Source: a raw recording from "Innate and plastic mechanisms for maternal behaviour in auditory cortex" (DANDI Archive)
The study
The authors imaged calcium in excitatory or inhibitory neurons of the auditory cortex of female mice while playing pure tones, tone trains, recorded pup distress calls and calls morphed in tempo. They ask how much of the cortex's sensitivity to pup calls is innate, and how experience with pups and oxytocin shape it.

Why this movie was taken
It is one of many recordings made to measure how cortical neurons respond to sounds, here trains of 32 kHz tones at several repetition rates. Mouse NV66 (C57BL/6, female; pup experience not described) was imaged in vivo by two-photon microscopy. The single grey panel shows a calcium indicator (type not recorded) in excitatory neurons; a cell brightens as calcium rises with firing. Raw rate 3.90625 Hz, about 0.26 s per frame; the clip is 58.62 s, raw frames 571-804 of 1620. Sound times are not stored, so brightening cannot be matched to a tone. Each frame is a running mean of 5 frames (1.3 s) with 1.1 px smoothing, which blurs fast changes. Contrast is fixed, the image is enlarged 1.5-fold, and motion and bleaching are uncorrected. Fine flickering grain is photon noise. Scale and orientation are unknown. The excerpt was not chosen for its content and may be uneventful.

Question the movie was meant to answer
Do excitatory neurons in this field change in brightness during the recording, and if so which ones, when and for how long?

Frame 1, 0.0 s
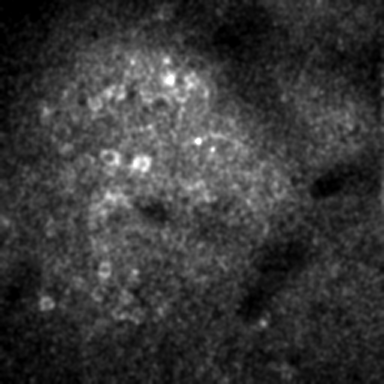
Excitatory neurons of the mouse auditory cortex lie here among a dense felt of their own dendrites and axons. When such a cell fires, voltage-gated channels admit calcium, which binds the indicator and brightens it. Pumps and exchangers then clear the calcium, so in other recordings a short burst typically leaves a signal that rises quickly and fades over about a second. Auditory thalamus and neighbouring cortical cells drive this firing, and excitatory responses are usually sparse. The 32 kHz trains ask which cells respond to this frequency and whether they follow its repetition rate.

Several somata show as rings around a dark centre, including an adjacent pair in the middle of the labelled patch, because the indicator stays in the cytoplasm and out of the nucleus, as expected in healthy cells. The small compact spots are probably dendrites cut in cross-section or brightly filled debris, and a thin curved process beside two of them is probably a neurite. The dark elongated gaps are probably blood vessels, which exclude indicator and shadow tissue below.

A few cells stand out over diffuse neuropil, but one frame cannot separate firing from strong indicator expression or better focus. This is the reference for later changes.

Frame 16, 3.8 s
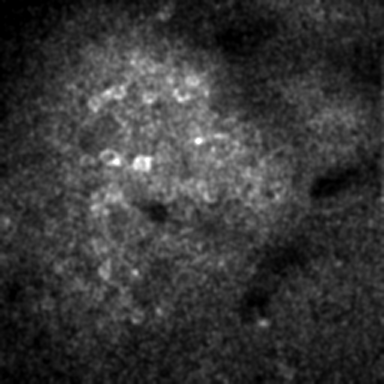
A few bodies in this field lose calcium signal together while their neighbours stay steady. The compact body near the upper edge of the labelled patch holds its brightness until about 2.8 s, then loses roughly two-thirds of its signal above the neuropil by about 3.8 s. A smaller body just above it and another at the left margin of the patch fade too. The ring-shaped neuron sitting apart at the lower left dips, brightens briefly near 2.3 s and sinks almost to the neuropil. Pumps and exchangers clearing calcium after firing would produce this, and the common timing suggests that a shared drive has eased, though nothing here identifies it.

The adjacent central pair stays bright, which fits strong indicator expression or raised resting calcium. Dim rings seem to open and close, but only by as much as photon noise allows, and small spots elsewhere keep their brightness. Movement in depth is therefore not needed to explain the fading. The neuropil does not brighten as a whole.

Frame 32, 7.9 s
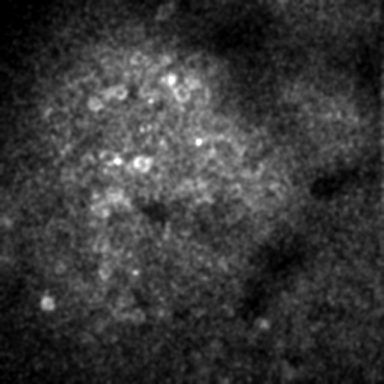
The isolated lower-left neuron gains calcium in two steps, as two bursts of spikes would produce. Its soma is close to neuropil level at 3.8 s, rises to a first, lower level by about 5.3 s, sags slightly, and climbs from 6.7 s to a plateau at 7.5-7.9 s with no decay yet. The second rise begins before the first has cleared, so the indicator signal adds up.

The compact upper body follows nearly the same course, climbing from about 4.3 s to more than twice its low level by 7.7 s. The smaller body above it and the one at the left margin join the second rise from about 7 s. Bodies this far apart, with quiet cells between them, probably share an input or a common state of arousal.

The tissue keeps the same section through this interval: the central pair and other rings change only within photon noise, and the neuropil shows no surge. That favours calcium over cells moving into the plane.

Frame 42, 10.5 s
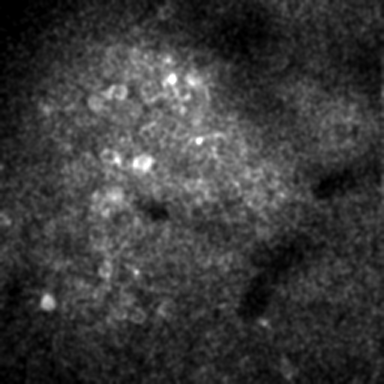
The isolated lower-left neuron fires again before its calcium has cleared. Its signal falls from about 8.4 s, losing over a third by 9.5-9.7 s, then climbs sharply from 10.0 s and is still rising at 10.5 s, in the same place and at the same size. Pumps and exchangers clearing calcium, followed by a new burst, would produce this slow fall and faster rise. The averaging blurs the exact onset, and without sound times the burst could be spontaneous or tone-driven.

The new burst is shared. The smaller body above the compact upper body sinks and returns on much the same schedule, and the left-margin body dips and brightens with it. The compact upper body stays close to its maximum throughout, so it probably keeps firing through the gap or its bursts run together.

The central pair and the other rings hold their brightness within photon noise, and the neuropil shows no matching surge. A small set of bodies is active, rather than the whole field.

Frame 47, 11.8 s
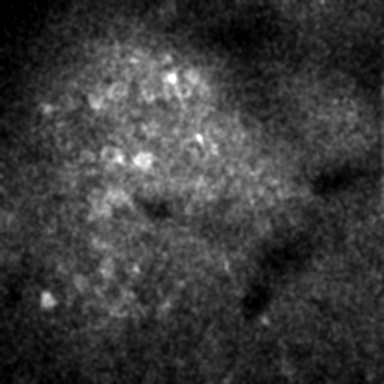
Calcium in the active set reaches its highest level so far. The isolated lower-left neuron peaks at about 10.8 s and has lost roughly a fifth of its signal by 11.8 s. The compact upper body and the smaller body above it peak with it, and the left-margin body peaks about half a second later. A burst shared by all four, followed by the start of clearance, would produce this. Because averaging spreads each change over 1.3 s, the true onset was probably sharper and the decay is only beginning.

The brain also slides sideways from about 11 s, by roughly a fifth of a soma diameter, carrying all structures together. The calcium rise began before the slide, so displacement did not create it. The animal may have moved while these cells were active, as brief movements do modulate a minority of auditory cortical excitatory neurons in other mice (PMC13326863).

The slide blurs fine structures, including the curved process. The central pair stays bright and the neuropil shows no general surge.

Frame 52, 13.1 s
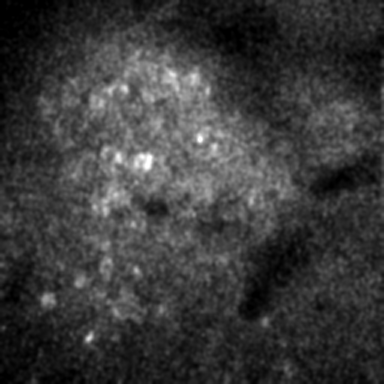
The active set is clearing calcium together. The isolated lower-left neuron loses over a third of its signal between 11.8 and 13.1 s, and the compact upper body and the bodies above it and at the left margin decline in step. Pumps and exchangers working after a shared burst would produce this common, gradual fall.

Two other structures brighten as these fade. A soma up and to the right of the isolated neuron gains modestly to about 12.7 s, perhaps from a small burst of its own. A small elongated body just below the isolated neuron is faint at 12.3 s, bright by 12.5 s and still bright at 13.1 s. Its steep rise would suit a brief calcium transient in a neurite or small cell. It appears while the tissue is sliding back from its sideways displacement, however, so a short excursion of the plane cannot be excluded for this one structure.

The right cell of the central pair stays bright, and the neuropil shows no surge.

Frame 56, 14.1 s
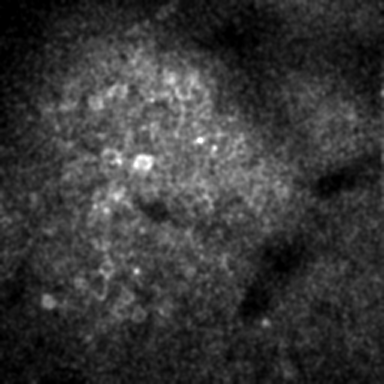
The isolated lower-left neuron and the compact upper body stop dimming at about half their peak and hold there from 13.3 to 14.1 s. Clearance alone would continue toward rest, so low-rate spiking probably keeps some calcium coming in. The smaller body above the compact one falls nearly to its surroundings instead, so the members of this set are not locked together completely.

The elongated body below the isolated neuron loses its signal at 13.6-13.8 s. Allowing for the averaging, it was strongly bright for only about half a second to a second. That is compatible with a short transient reported by a fast indicator, but the tissue was still sliding back from its sideways shift, so a calcium event and a brief movement cannot be told apart here. A faint trace remains in its place.

The soma up and to the right of the isolated neuron dims slowly from its modest peak. The central pair is steady and the neuropil shows no surge; finer details sharpen as the slide subsides.

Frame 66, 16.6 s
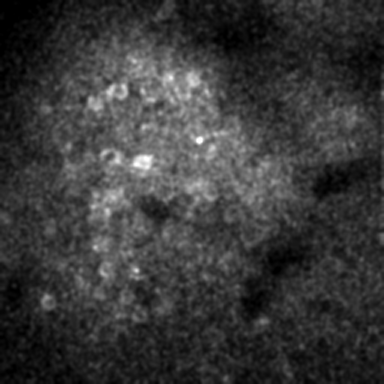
The active cells stay partly raised, without a strong new burst. The isolated lower-left neuron holds at about half its last peak, and the compact upper body declines slowly below that. A signal held up for more than two seconds fits continued low-rate firing better than simple clearance, which would have brought it closer to rest. The left-margin body alone gives a short rise near 14.8 s, so each member can also fire separately.

A diffuse patch below and to the right of the central pair becomes slightly brighter from about 14.8 s and stays so. This could be weak firing in a cell there, but the change is small.

The sideways slide has almost ended by 16.6 s. The rings, including the central pair and the upper-left somata, keep the same underlying outlines, and their apparent opening and closing is within photon noise. Nothing indicates a new section through these cells, and the neuropil shows no general surge.

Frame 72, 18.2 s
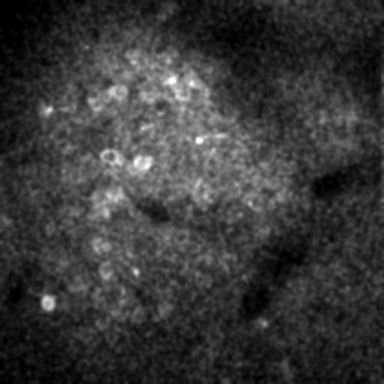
The shared activity returns as a strong burst. The isolated lower-left neuron doubles its signal from about 17.2 s to 18.2 s and is still rising. The left-margin body, with a thin process that is probably a neurite, climbs with it to its brightest so far, and the compact upper body and the one above it also rise. Spikes admitting calcium in several cells at once would produce this, driven by a common input or a change of arousal.

The isolated neuron brightens as a nearly filled disc, centre included. That does not require a new section level: cytoplasm above and below the nucleus adds to the optical section, and in hippocampal neurons calcium passes freely into the nucleus (PMC1950097), where any indicator present would report it.

The central pair, the upper-left somata and the curved neurite keep their brightness within photon noise, so the tissue is not visibly moving in depth. The neuropil shows no general surge, which keeps the burst confined to a small set.

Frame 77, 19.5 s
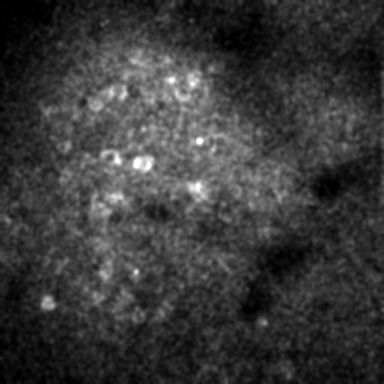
A different cell now takes in calcium. The body below and to the right of the central pair climbs from a faint patch at 18.2 s to one of the brightest structures at 19.5 s, with no decay yet. A burst of spikes would do this, and because the averaging window lasts about as long as the rise, the true onset may be sharper. It brightens in place, with an irregular outline that could be a soma seen with its proximal dendrites.

The earlier active set is past its peak. The isolated lower-left neuron tops out at about 18.4 s and has lost nearly a third by 19.5 s, the left-margin body loses about half its signal, and the compact upper body declines more gently. So the new cell fires as the others clear, which argues against a single drive or a tissue shift affecting all of them.

The central pair keeps its outlines within photon noise, and the neuropil shows no surge.

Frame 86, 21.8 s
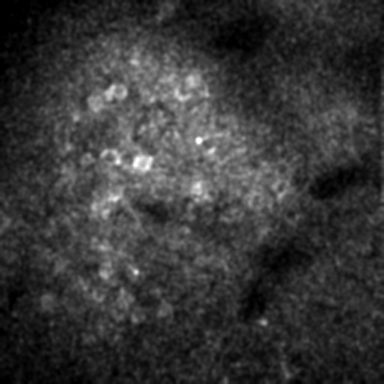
The cell below and to the right of the central pair begins to clear its calcium. It stays near its peak from 19.7 to about 20.5 s, then declines gradually and still keeps about two-thirds of its signal at 21.8 s. Fast rise, short plateau and slow fall in the same place, with little change in size, are what a burst followed by clearance would leave, making this one of the better calcium events so far.

A small body below the upper-left somata rises from about 21.0 s and is close to its maximum at 21.5-21.8 s. It brightens later than the first cell, so the two may belong to another group firing in sequence, or may be independent.

The earlier active set keeps falling: the isolated lower-left neuron, the compact upper body, the body above it and the left-margin body all drop well below their 18 s levels. The central pair stays bright, and the neuropil shows no general surge.

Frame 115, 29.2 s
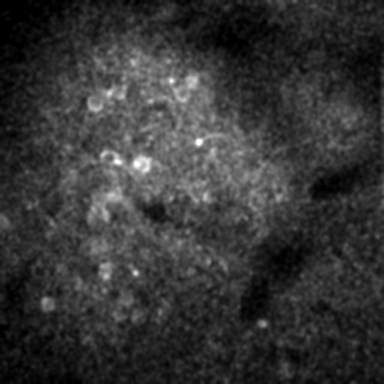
The active set goes quiet, then resumes weakly. The isolated lower-left neuron, the compact upper body, the body above it and the left-margin body sink together to a low from about 22.5 to 25 s. All four give a small rise near 26 s and another at 28.7 s. In the isolated neuron these peaks are about half of the 18 s burst, so fewer spikes were probably fired. By 29.2 s the decline has started again.

The cell below and to the right of the central pair finishes its slow fade, reaching neuropil level by about 24 s. Its whole event lasts some five seconds, with a decay of three to four, longer than a single short burst would leave, so firing probably continued at a falling rate. The small body below the upper-left somata fades by 23 s and gives a weaker second rise near 25 s.

The central pair and the soma at the upper edge keep their brightness within photon noise, and the neuropil shows no surge.

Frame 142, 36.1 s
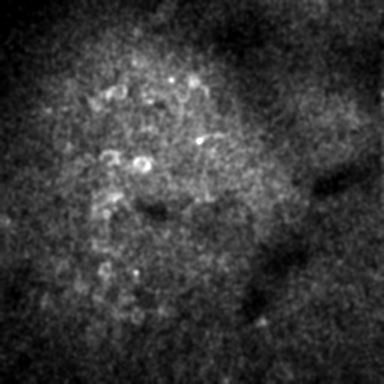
The active set clears its calcium and then falls largely silent. The isolated lower-left neuron and the compact upper body drop together over about a second to near-resting levels by 30.2 s, as clearance after a small burst would give. Averaging and noise hide the exact shape of the tail. From then until about 34.5 s the set stays low, apart from a weak rise in the isolated neuron near 33.8 s.

The compact upper body, which lies immediately left of the soma at the upper edge, then begins to brighten from about 35 s, with the left-margin body. The isolated neuron has not yet followed at 36.1 s. Small differences in timing like this suggest separate cells with partly shared input rather than one common displacement.

The lower spot beside the curved neurite and the rings of the central pair vary only within photon noise, so there is no sign that the plane moves away and returns. The neuropil shows no general surge.

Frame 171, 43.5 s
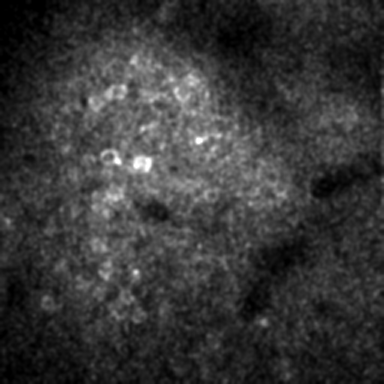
A shared calcium episode builds, peaks and clears. The isolated lower-left neuron rises from about 37.5 s to a peak at 38.9 s, stays raised until about 41 s and is nearly back to rest by 43.5 s. The compact upper body, already partly raised at 36.4 s, peaks at the same moment, and so do the body above it and the left-margin body; all four then decline over the following four seconds. A burst, continued firing at a lower rate and then clearance by pumps and exchangers would produce this fast rise and slow fall. The common peak points to shared drive.

A soma up and to the right of the isolated neuron also brightens modestly, peaking slightly earlier at about 38.4 s.

The central pair and upper rings keep the same outlines within photon noise while the isolated neuron nearly triples its signal and loses it again. Movement in depth would probably have changed those neighbours too. The neuropil shows no general surge.

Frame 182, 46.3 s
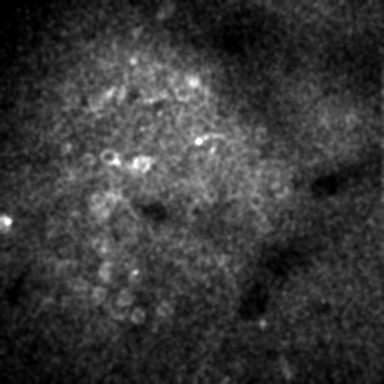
A compact body at the left border of the field takes in calcium abruptly. It sits at a steady faint level until 45.3 s, jumps at 45.6 s and is among the brightest structures at 46.3 s. Averaging spreads any step over 1.3 s, so the true jump probably occurs within a single raw frame, about 0.26 s, near 46.1 s. Voltage-gated channels opening during a strong burst would produce so sudden a rise. The body was already faintly visible in the same place, and the rest of the tissue neither slides nor changes section, so it has probably not moved into view. No nuclear ring identifies it as a soma.

The active set is at one of its lowest points: the isolated lower-left neuron, the compact upper body, the body above it and the left-margin body all stay near rest through this interval. The new event is therefore probably independent of their shared drive.

The central pair stays bright and the neuropil shows no general surge.

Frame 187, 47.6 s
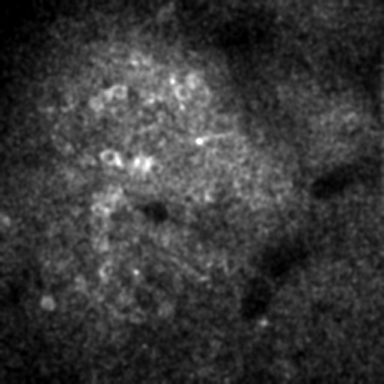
The body at the left border clears its calcium after its sudden jump, strengthening the case that it fired. It holds to 46.6 s, then falls in successively smaller steps at 46.8, 47.1 and 47.4 s to a level only slightly above its starting one. A single bright frame would have vanished all at once when it left the averaging window. The graded fall means that the underlying signal decayed over about half a second to a second, as pumps, exchangers and a fairly fast indicator would give after one brief burst. The steep onset and slower decay fit calcium better than a structure crossing the plane.

The shared set is becoming active again. The compact upper body begins to rise from about 46.8 s, and the isolated lower-left neuron and the left-margin body follow, still climbing at 47.6 s. Renewed spiking in these cells, probably from common drive, would do this.

The central pair and other rings change only within photon noise, and the neuropil shows no surge.

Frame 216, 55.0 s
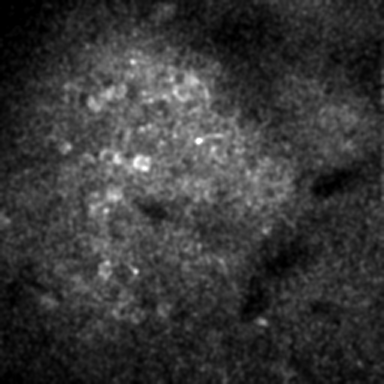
The active set stays raised for about five seconds, its longest high plateau since the opening of the clip, then clears. The isolated lower-left neuron peaks near 48.1 s, sags slightly, and rises again to a second peak at 52.2-52.5 s, while the compact upper body and the left-margin body hold a similar plateau. The small body above the compact one also peaks at about 52.2 s. Repeated bursts arriving before calcium can clear would keep the signal up in this way.

After 52.5 s the decline is staggered. The isolated neuron falls to under half by 53.8 s, with a brief rebound near 54.3 s, and the left-margin body fades alongside it, but the compact upper body stays raised until about 54 s. Separate clearance and firing in individual cells explain such differences better than a shift of the whole tissue.

The central pair and the lower spot beside the curved neurite vary only within photon noise. The neuropil shows no general surge.

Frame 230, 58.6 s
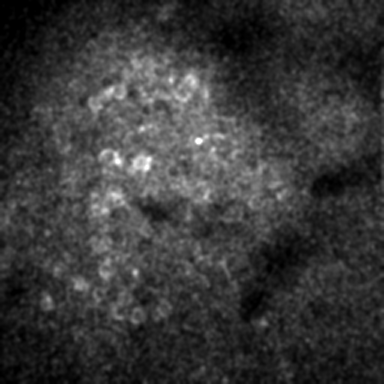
The isolated lower-left neuron gives one more modest calcium rise. It is near rest until 56.5 s, climbs from 56.8 s to about 58 s, and has eased only slightly when the clip ends. The compact upper body rises slightly ahead of it, peaking near 57.3 s, and the small body above it follows, so the shared drive probably acts again. A second soma up and to the right of the isolated neuron also brightens from 57.5 s to its highest level of the clip; it has risen only partly in step with the set before, so it may be answering a different input. The central pair stays bright and the neuropil shows no surge.

Over the clip, four bodies rise and fall together, mostly for about one to five seconds at a time, while the rings around them stay constant within photon noise. Changing calcium is therefore the likeliest explanation, and a few other bodies fire once or twice on their own. No response can be assigned to tones, because the sound times are not stored.

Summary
Excitatory neurons of auditory cortex report firing through calcium: spikes open voltage-gated channels, the indicator brightens, and pumps and exchangers return calcium to rest. Across this minute most somata, including the bright central pair, stay steady and the neuropil never surges, so visible activity is sparse. Four separated bodies rise and fall together: the isolated lower-left neuron, the compact upper body, a smaller body just above it and a small one at the left margin of the labelled patch. Their strongest shared peaks fall near 8, 11, 18 and 39 s, with a long episode from about 48 to 53 s and quiet periods around 25, 30-35 and 44-46 s. Other bodies fire separately: one below and right of the central pair (18.5-24 s), one below the upper-left somata (21-23 s), and one at the left border of the field, with a jump near 46 s and a decay of about a second. Apart from a sideways slide at 11-15 s, the tissue holds nearly still. Rings that seem to open and close do so only within photon noise, so movement in depth is not needed to explain these events.

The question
Yes: a few structures do change in brightness, and calcium is the likeliest cause. The isolated lower-left neuron varies most, by up to about sixfold above its surroundings, mostly in episodes of about one to five seconds; three other bodies share most of them. The body below and right of the central pair gives one event of about five seconds, and the one at the left border one event of about a second. A flash below the isolated neuron at 12.3-13.6 s coincides with the sideways slide and stays uncertain. Most cells show no change above photon noise, so weak firing in them could be missed. With no sound times, the movie cannot show tone responses or whether cells follow the repetition rate.

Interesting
1. Four separated bodies share their calcium rises. In two other recordings of this field, made with 11 kHz trains and with pure tones, the same four also rise and fall together, so drive specific to 32 kHz is unlikely to explain it. Arousal or small body movements are plausible: about 6% of auditory cortical excitatory neurons were modulated by spontaneous whisking in other mice (PMC13326863), and a small fraction of cells stays strongly correlated over days (PMC6968873). Confidence in the coupling is high, in its cause low. Pupil and body video with sound times would test it.

2. The adjacent central pair stays bright for the whole clip while other bodies in the field change. This could mean strong indicator expression, raised resting calcium or sustained firing; expression seems likeliest, with moderate confidence. A calcium-insensitive marker in the same cells, or lifetime imaging with a suitable indicator, would separate these.

3. The body at the left border jumps within about a quarter of a second and decays over about a second, faster than the slow fall of the cell below the central pair. A single burst in one and prolonged firing in the other would explain this, with moderate confidence, as both should carry the same indicator. Faster imaging with simultaneous electrical recording would show the spikes behind each.

